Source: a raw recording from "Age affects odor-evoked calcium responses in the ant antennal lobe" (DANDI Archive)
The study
The authors use volumetric two-photon calcium imaging in living clonal raider ants (Ooceraea biroi) to ask whether odour coding in the antennal lobe differs between young, nurse-like ants (about two weeks old) and older, forager-like ants (about two months old). Ants were given five general odorants or two alarm pheromones, at 3% or 48%, or the paraffin oil solvent.

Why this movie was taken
It is one of many recordings in that collection, not chosen for what it shows. An 18-day-old worker (clonal line B) receives 48% ethanol, a general odorant, triggered from 2.4 to 7.4 s. GCaMP6s reports calcium in Orco-positive olfactory sensory axons in the glomeruli. Right antennal lobe; up is lateral, right is anterior. Top row: mean of 4 planes 25-70 µm deep; bottom row: mean of 4 planes 85-130 µm deep; glomeruli outside them are missed. Left: fluorescence. Right: dF/F against the first 3 volumes (dark grey none, brighter a rise, black a fall). 40 volumes, 1.21 s apart, 0 to 47.18 s; 0.385 µm per pixel. Planes were aligned in x and y only, so depth shifts can produce flicker or bright and dark mottling; bleaching is uncorrected.

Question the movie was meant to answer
Does calcium in the glomeruli change when this young ant is given ethanol, and if so where, when and for how long?

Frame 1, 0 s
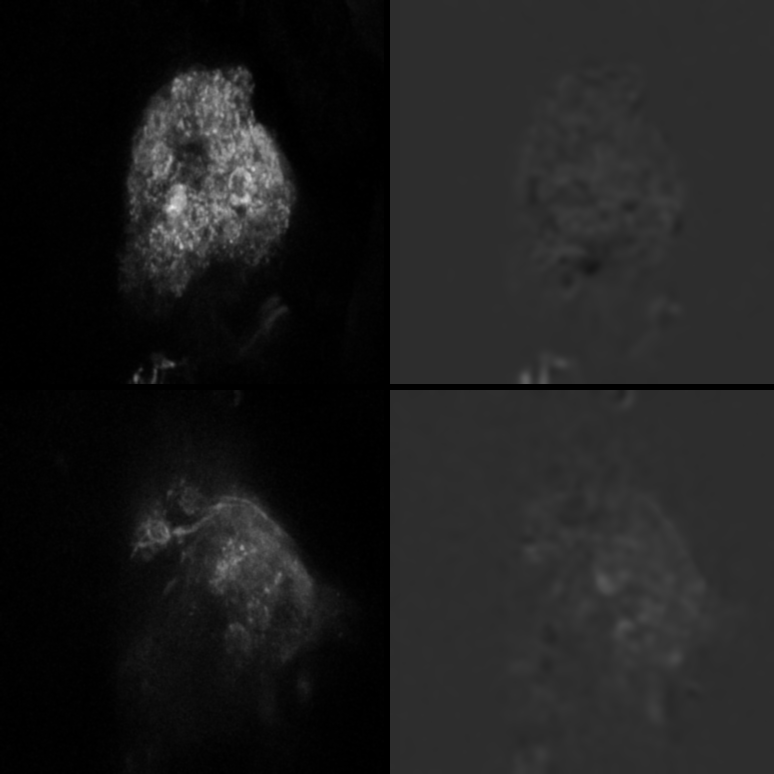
The right antennal lobe is the ant's first olfactory relay. Orco-positive sensory neurons in the antenna send axons here, and in insects, axons sharing a receptor type generally converge on the same glomerulus, where they synapse onto projection neurons and local interneurons. Clonal raider ants have about 500 glomeruli, so an odour can be encoded by which ones are active. When receptors open, antennal neurons fire, calcium enters their terminals and GCaMP6s brightens; the signal therefore reports sensory input, not lobe output. Ethanol will test which glomeruli this input reaches in a young worker.

The lobe is now at rest, 2.4 s before the odour. Basal GCaMP6s fluorescence outlines a dense mass of granular axon terminals in the shallower planes, with some rounded, rim-bright glomeruli. Deeper, an axon bundle follows the anterolateral margin to a small posterolateral glomerular cluster, while other terminals lie more centrally. dF/F is nearly flat, partly because this volume belongs to its own baseline. Faint patches in the deeper central and anterior lobe could be spontaneous activity or slight depth shifts, while the bright fibres posteromedial to the shallow lobe probably reflect movement. None can be an ethanol response.

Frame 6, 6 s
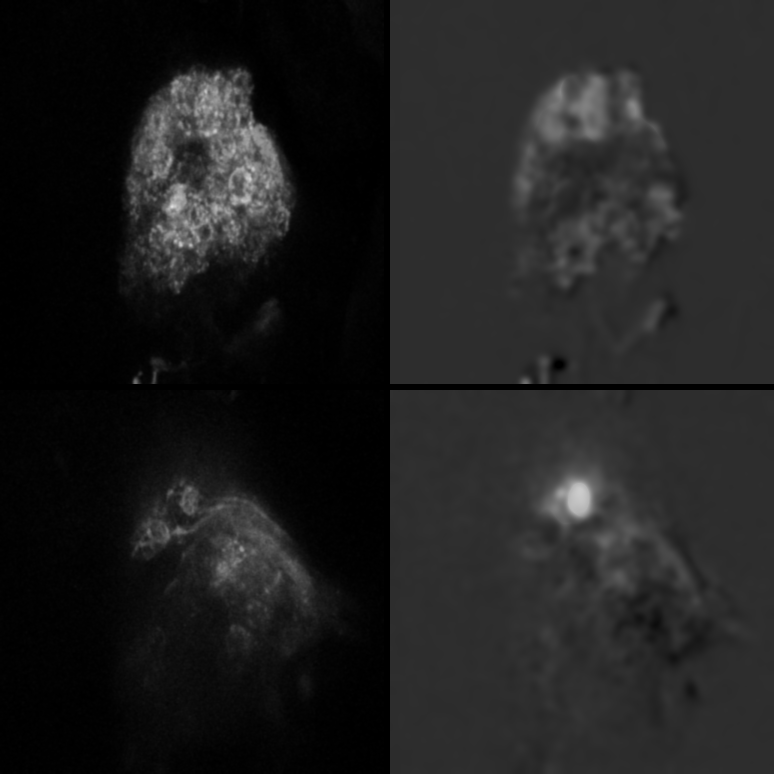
Ethanol is now driving sensory input to a restricted part of the lobe. The strongest response is in one glomerulus of the deep posterolateral cluster, the more anterolateral of its two clear rings, whose fluorescence has doubled while its neighbour stays flat. Their different receptors are the likely reason. Shallower terminals along the lateral lobe are about 28% brighter, as is a small group at the anterolateral corner; the posterior margin follows more weakly.

The glomerulus and the lateral terminals were silent at 3.6 s, rose by 4.8 s and are stronger at 6 s, so calcium is still building during the pulse. The 1.2 to 2.4 s lag after the trigger probably combines odour travel to the antenna with the speed of GCaMP6s and of volume scanning; spike conduction is far too fast to explain it.

The anterior edge of the shallow lobe brightens by about a fifth with its outlines in place, so it may be joining too. The weak shallow medial patches and the deep lateral band are less certain, because paired bright and dark edges on the axon bundle suggest slight movement. The darker deep anterior lobe began dimming before these rises, so it is not clear evidence of inhibition.

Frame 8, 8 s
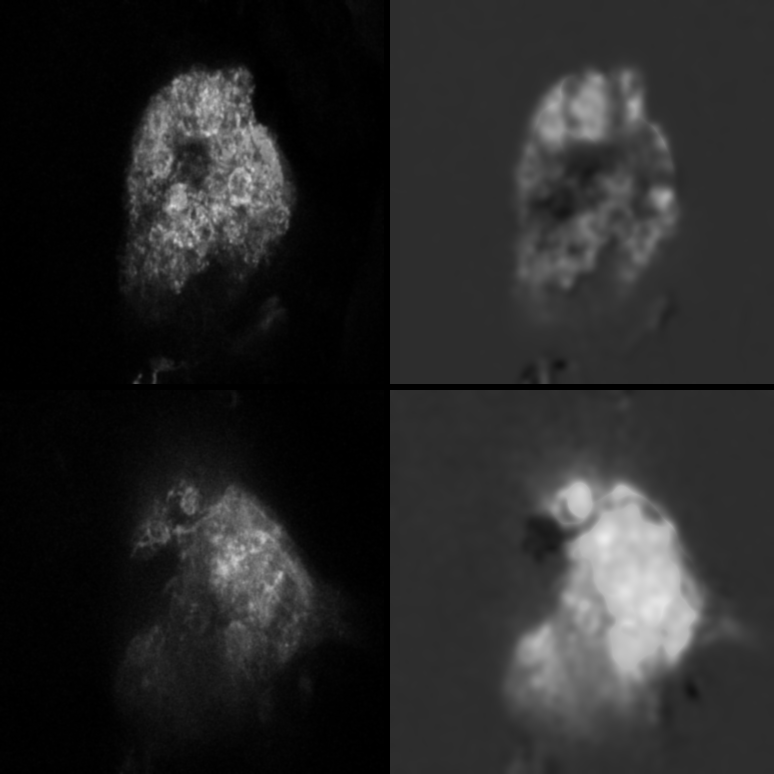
Sensory input now spreads beyond the first responders, while the posterolateral glomerulus stays at about 2.2 times its resting fluorescence 1 s after the pulse. Its neighbour still does not rise, and the lateral shallow terminals have strengthened slightly since 6 s. Residual ethanol, continued receptor firing and slow GCaMP6s decay could each prolong the first response. Prolonged calcium responses also occur in fly sensory axons (PMC5960692).

Calcium probably rises across much of the deep lobe as well. The central core and medial lobe climb by about 40% at 7 s and are more than double their resting level by 8 s. Both posterolateral rings and the shallow glomerular landmarks stay recognisable and in place, so a sudden large displacement is not the simplest reading. Newly bright granular terminals come to hide part of the anterolateral axon bundle, which itself brightens.

So broad a rise is unlikely to come only from receptors tuned to ethanol. A high vapour dose reaching many receptor types, arousal or some other general excitation of the axons could produce it. A slight depth shift could add to it, and the small dip of the neighbouring glomerulus cannot be taken as inhibition.

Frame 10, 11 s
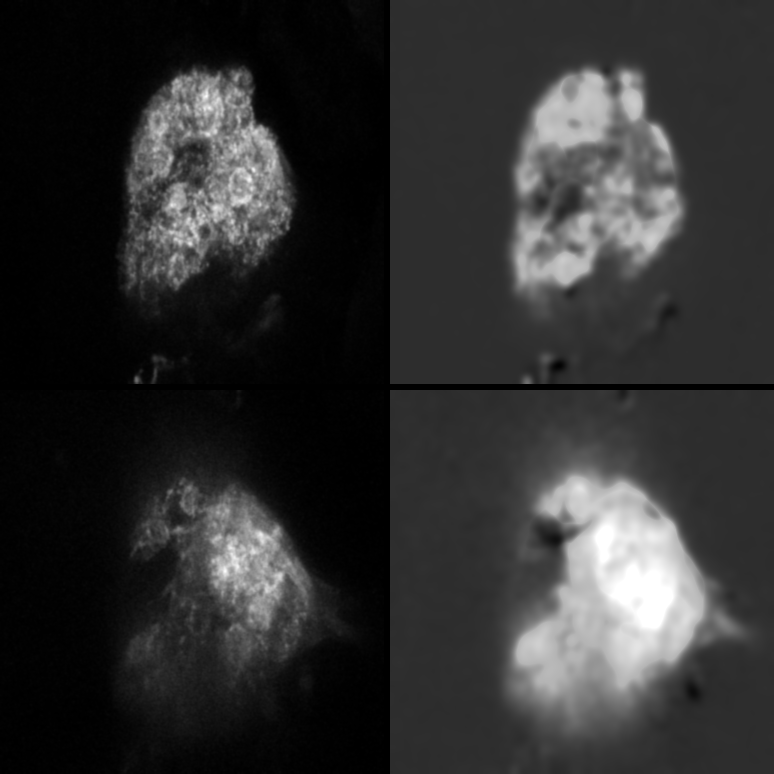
Calcium in the sensory axons keeps climbing across the lobe 3 to 4 s after the ethanol pulse ended. The deep core reaches about three times its resting fluorescence, the medial deep lobe rises with it, and the lateral shallow group reaches 1.8 times. The posterolateral glomerulus holds its signal without a clear further rise. Slow GCaMP6s decay can prolong a response but cannot explain increases this late, so the axons are probably still being excited.

The rise follows a sequence: the deep core leads, the lateral, posteromedial and anterior shallow terminals follow, and the hollow shallow centre is only now beginning to brighten. Such a spread over seconds could reflect differences in receptor sensitivity to lingering vapour, or a general excitation moving through the axons; the movie cannot say which.

The two posterolateral rings and the main shallow glomeruli keep their places, although finer shallow outlines are changing. A tapered tract, perhaps incoming antennal axons, also becomes clearer at the anterior edge of the deep lobe. Some slow depth drift may therefore contribute. The neighbouring glomerulus stays near its resting level, so its dark patch does not show sustained inhibition.

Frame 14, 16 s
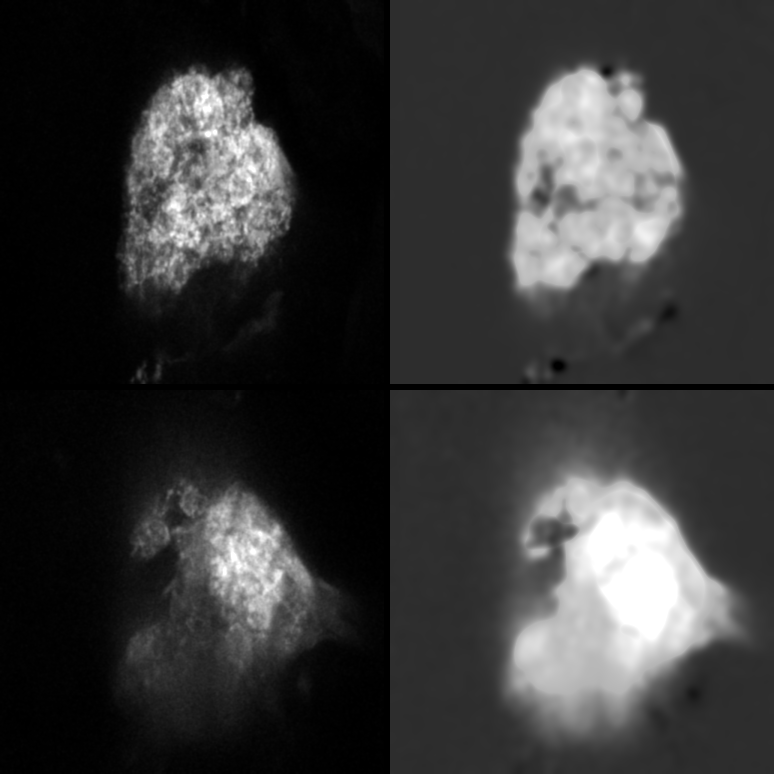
The calcium rise is now lobe-wide and still growing more than 8 s after the odour ended. On average the deep lobe is about 3.2 times, and the shallow lobe about twice, its resting fluorescence. The shallow lobe's dim centre fills quickly between 11 and 13 s, then more gradually, reaching 2.7 times its starting level. The deep core, after pausing near 12 to 13 s, climbs again at 16 s.

Brightening at both depths is hard to explain by moving the brain through the imaged planes. The deep core is now brighter than nearly all of the shallow tissue was at rest, so displacement alone could hardly supply that much fluorescence. Most of this rise is probably real calcium in many kinds of sensory axon. Its cause is unknown: lingering vapour, arousal or a general excitation of the axons would all recruit more than ethanol-tuned receptors.

The responding glomerulus holds about 2.3 times its resting level, and its ring remains distinct beside the brighter core, so its response can still be followed. Its formerly flat neighbour has begun to brighten for the first time, which argues against sustained inhibition there. Fine shallow texture has changed since the start, so slow drift probably adds to the pattern.

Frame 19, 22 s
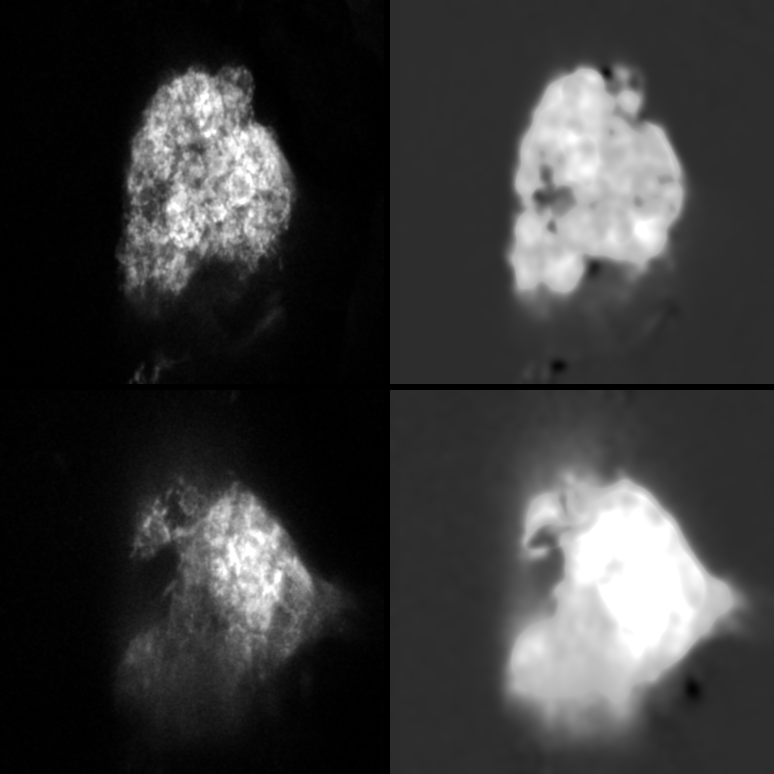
The lobe-wide calcium rise peaks and begins to turn. It climbs through 17 s to a maximum near 18 s, when the deep lobe averages about 3.9 times and the shallow lobe 2.3 times resting fluorescence; by 22 s each has lost roughly a tenth of that rise. GCaMP6s decay from a 5 s pulse should already have been falling, so the axons were probably still excited until about 18 s.

The formerly flat posterolateral neighbour is recruited last. It brightens by about 60% between 15 and 18 s, and bright granules appear along its lateral side. This could be late sensory input, or partly tissue drifting into these planes, since the granules were not outlined before.

The responding glomerulus follows a different course. It falls from about 2.5 to 1.9 times its resting level between 18 and 22 s, much faster than the core around it, while its ring remains visible. Its receptor input has probably ended or weakened, and earlier than whatever sustains the lobe-wide rise. Slight drift may contribute to the darker slit that crosses it.

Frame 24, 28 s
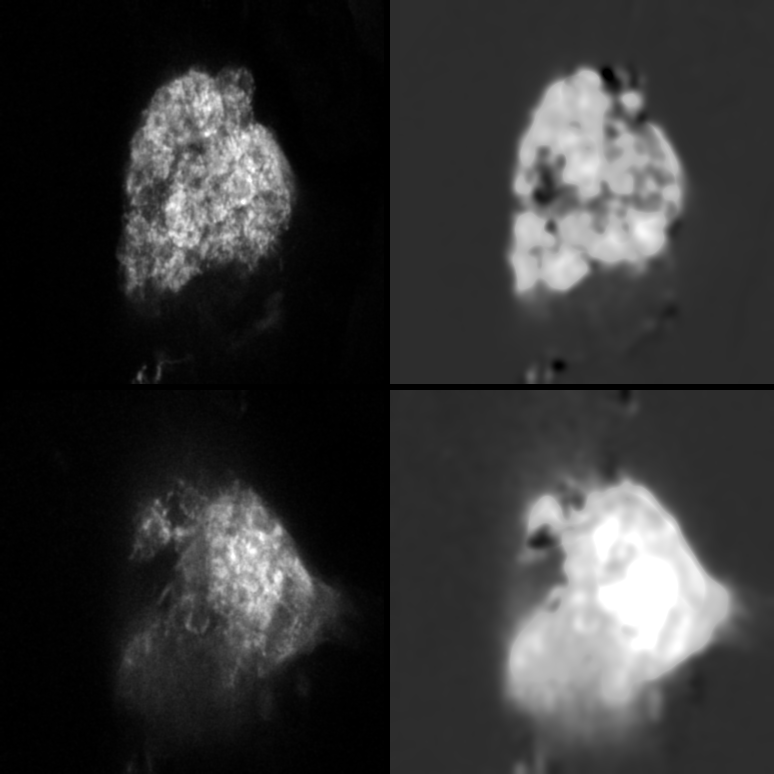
Sensory-axon calcium is falling back toward rest across the lobe, about 20 s after the ethanol ended. The decline began after 18 s and is gradual at both depths, bringing the deep lobe to about 3.1 times and the shallow lobe to 1.8 times resting fluorescence. Most shallow glomeruli keep their outlines as the very bright deep core shrinks. The anterior half of the shallow lobe breaks into a mosaic of near-baseline gaps between still-raised glomeruli. Different input histories or clearance rates could produce that patchiness, with bleaching adding to the fall.

The posterolateral glomerulus that first answered ethanol leads the decline. It has dropped to about 1.35 times its resting level and has lost half its rise by 24 s, while the deep core is still above three times. Its faint ring is still in place, so this is probably the end of its response rather than its disappearance from view.

A small ring emerges medially in the deep lobe from about 23 to 24 s, either a glomerulus uncovered as its bright surroundings fade or one drifting into view. The dark patch beside the neighbouring glomerulus deepens, but with drift possible it does not show inhibition.

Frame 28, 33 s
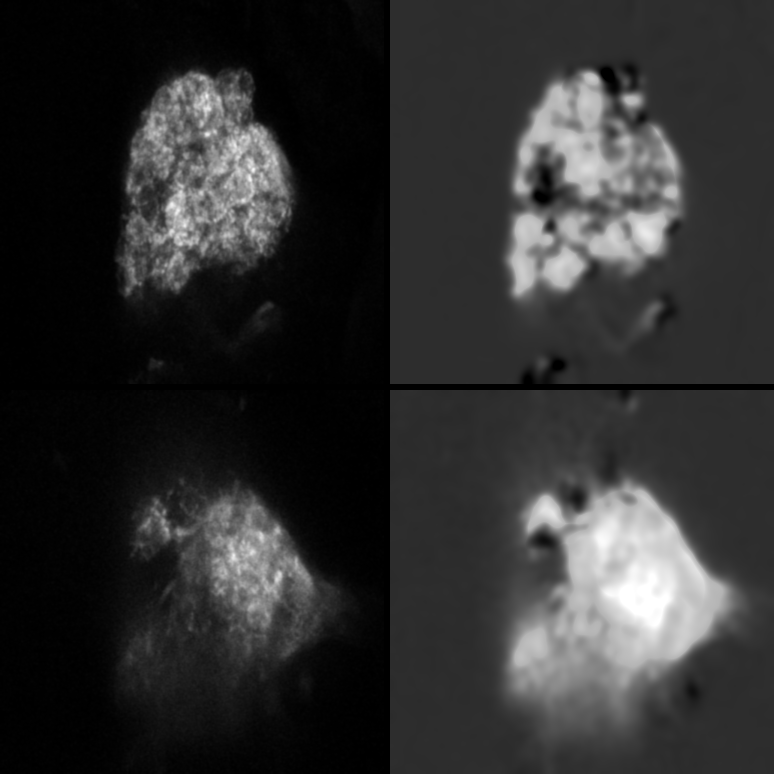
Calcium in the sensory terminals continues its slow fall toward rest, about 25 s after the ethanol ended. The deep core has lost half its rise by now and the shallow lobe more than half; the brightest part of the core shrinks a little in each volume. Gaps widen between shallow glomeruli that hold their outlines, while a medial row stays raised. Such gradual, uneven fading fits different clearance rates or residual activity, although bleaching and slow drift could contribute.

The first-responding posterolateral glomerulus is back at its resting brightness, with its faint outline still recognisable. Its response has therefore faded by about 33 s, allowing that uncorrected bleaching and haze from the bright core pull this estimate in opposite directions. Its neighbour remains about 30% raised, with a bright lateral cap and a darker medial patch that barely change.

The fibres posteromedial to the shallow lobe fade sharply between 30 and 31 s, as a tubular profile becomes clear nearby, but they have shifted from volume to volume since the start and are a poor guide to the depth of the lobe. The small medial ring in the deep lobe fades too. The dark posterior shallow patches do not demonstrate inhibition, and no new odour-like response appears.

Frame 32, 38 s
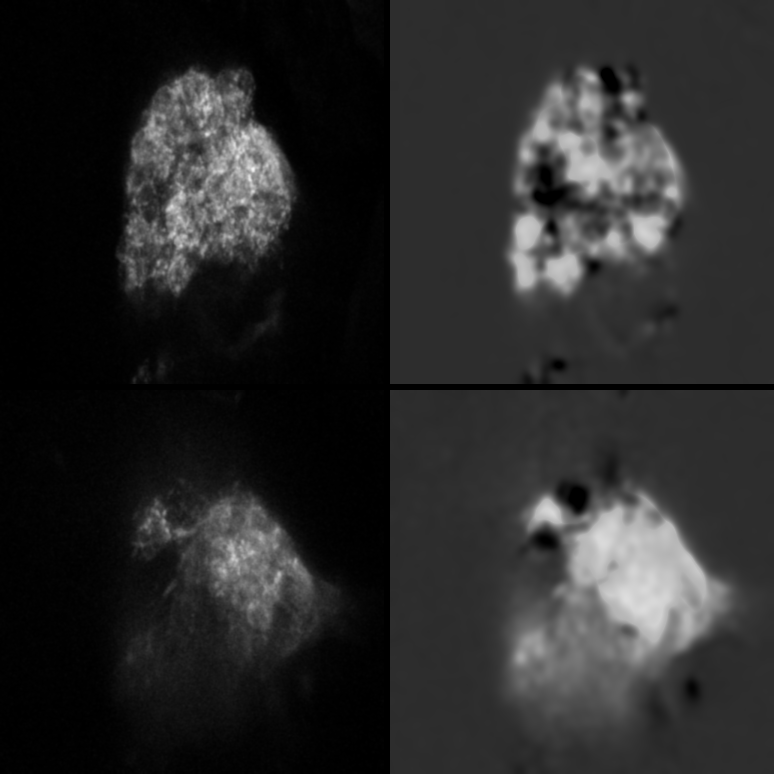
Fluorescence in the sensory terminals keeps falling about 30 s after the ethanol ended, probably through calcium clearance combined with bleaching and slow drift. In the deep core the brightest zone fades volume by volume until it is little brighter than its surroundings, and the medial deep tissue dims with it. The deep lobe now averages 1.8 times, and the shallow lobe 1.35 times, resting fluorescence. In the shallow lobe the gaps between glomeruli darken and widen, while a few medial glomeruli stay raised.

The core's fine pattern becomes more like its starting pattern as it dims, which fits terminals returning toward rest in roughly the same tissue. The fibres posteromedial to the shallow lobe reappear from about 34 to 35 s, but their steady flicker says little about the lobe itself.

The dark patch growing at the anterolateral side of the posterolateral cluster is the glomerulus that first answered ethanol. It falls from its resting level at 35 s to about a quarter below it at 38 s, and its ring gives way to sparse threads. Bleaching plus tissue leaving these planes explains this better than late inhibition.

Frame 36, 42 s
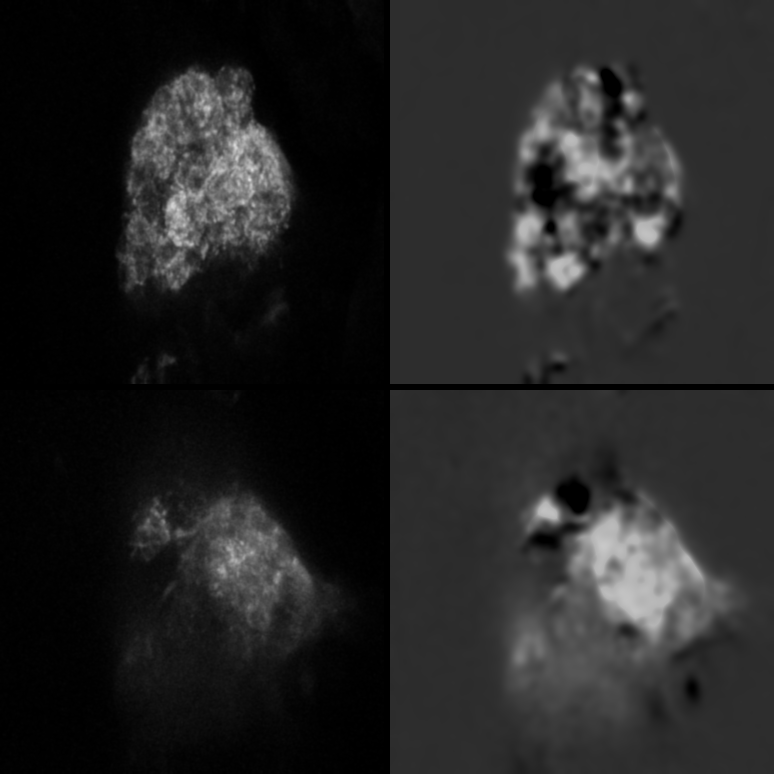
Calcium in the sensory terminals probably keeps falling about 34 s after the ethanol ended. The deep lobe dims steadily, to 1.4 times its resting fluorescence: the raised core contracts away from its posterior and anterior flanks, small gaps open inside it from about 40 s, and the medial tissue and anterior tract fade too. Such gradual loss fits clearance, bleaching or slow drift, and the decline alone cannot separate them.

The shallow lobe averages only about a fifth above rest and changes little from 39 to 42 s. Its rounded, rim-bright glomeruli no longer match those seen at the start: the large anterior ring and the bright posterior patch both have altered outlines. The brain has therefore probably drifted gradually to a slightly different depth, so the remaining bright and dark mosaic mixes calcium with anatomy.

In the posterolateral cluster the bright cap shrinks and the dark areas beside it spread. The first-responding glomerulus is now well below its starting brightness with its ring no longer clear, so inhibition cannot be read there. Several posterior and medial shallow glomeruli stay raised, and no new odour-like response appears.

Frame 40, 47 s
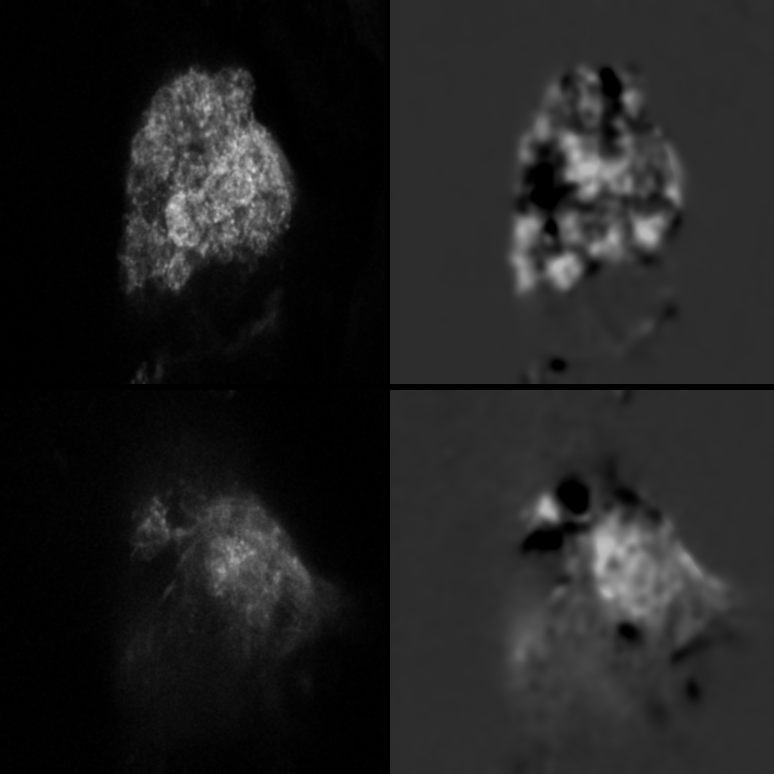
The lobe has come most of the way back toward its starting brightness 40 s after the ethanol ended, but not to its starting pattern. The deep lobe now averages about 1.2 times, and the shallow lobe 1.1 times, resting fluorescence. The raised core still dims and opens into a mosaic of gaps; its posterolateral edge fades least, with a thin bright strip left along the anterolateral margin. Clearance of terminal calcium probably dominates, with bleaching and drift adding to it.

A few medial shallow glomeruli brighten slightly between 46 and 47 s while the nearby fibres change shape, so movement is as likely as new input. The dark patches around the posterolateral cluster and medial to the deep core spread or deepen, but the cluster's anatomy has altered, so inhibition cannot be inferred.

Overall, ethanol's clearest input is the early rise in one posterolateral glomerulus, with lateral shallow input, beginning between 3.6 and 4.8 s. The glomerulus stayed raised to about 19 s and had faded by about 33 s. A slower, lobe-wide calcium rise followed from 7 s, peaked near 18 s and is almost over; it is probably not a selective response to ethanol.

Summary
Orco-positive sensory axons carry receptor input from the antenna into glomeruli, where GCaMP6s brightens as calcium enters their terminals. The lobe was near rest at 0 s and still silent in the first-responding regions at 3.6 s. By 4.8 s, during the ethanol pulse, one glomerulus of the deep posterolateral cluster and a lateral shallow group brightened. By 6 s the glomerulus had doubled its fluorescence, while its neighbour stayed flat.

A second, broader rise began in the deep core at about 7 s and reached the shallow lobe, then its dim centre, by 13 s; the neighbouring glomerulus joined last, at 16 to 18 s. At its peak near 18 s the deep lobe averaged 3.9 times and the shallow lobe 2.3 times resting fluorescence. Both depths rose together while the main glomerular landmarks stayed in place, so most of this was probably real calcium rather than a sudden brain shift. It faded smoothly to 1.2 and 1.1 times by 47 s, half gone by about 30 to 33 s. Slow drift changed the finer anatomy, most clearly late in the movie.

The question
Yes for the early response. Calcium very probably rises in one deep posterolateral glomerulus, and in lateral shallow terminals, starting between 3.6 and 4.8 s (1.2 to 2.4 s after the trigger). The glomerulus stayed at about 2.2 to 2.5 times rest from 7 to 19 s, lost half its rise by about 24 s and was back at resting brightness by about 33 s; haze from the core and bleaching make the exact end uncertain. In another ethanol trial from this ant, a posterolateral glomerulus and shallow anterolateral terminals rose with the same onset. That glomerulus peaked at 1.9 times and was near rest by about 23 s. Without a solvent trial, ethanol cannot be separated from stimulus flow.

The lobe-wide rise is less clearly an ethanol response. It was much smaller in the ant's other ethanol trial (deep lobe 1.3 times), absent in two other young ants given ethanol, but just as large when this ant received 3-hexanone. The late dark patches fit bleaching and drift better than inhibition.

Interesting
1. Neighbouring posterolateral glomeruli differed during the pulse: one doubled, the other did not change. Differently tuned receptors would explain this. Confidence is high for the difference and moderate for the cause. Solvent and concentration trials, with every volume registered in three dimensions, would test it.

2. A slow calcium rise swept from the deep core to nearly all sensory axons and peaked about 11 s after the odour ended. Lingering vapour, arousal or a general excitation of the axons could drive it. Clonal raider ant pupae show synchronous, rhythmic activity across olfactory sensory neurons (PMC13733831), so population-wide activity is possible in this species, though at another stage. I am fairly confident that calcium rose broadly, not of its cause. A calcium-insensitive fluorophore in the same axons, solvent and blank trials, and films of the antennae would help.

3. The first-responding glomerulus declined several seconds ahead of the deep core, which suggests that ethanol-driven input and the broad rise are separate processes. Confidence is moderate, because haze and drift affect both. Longer recordings at lower concentrations, where the broad rise may be missing, could separate them.

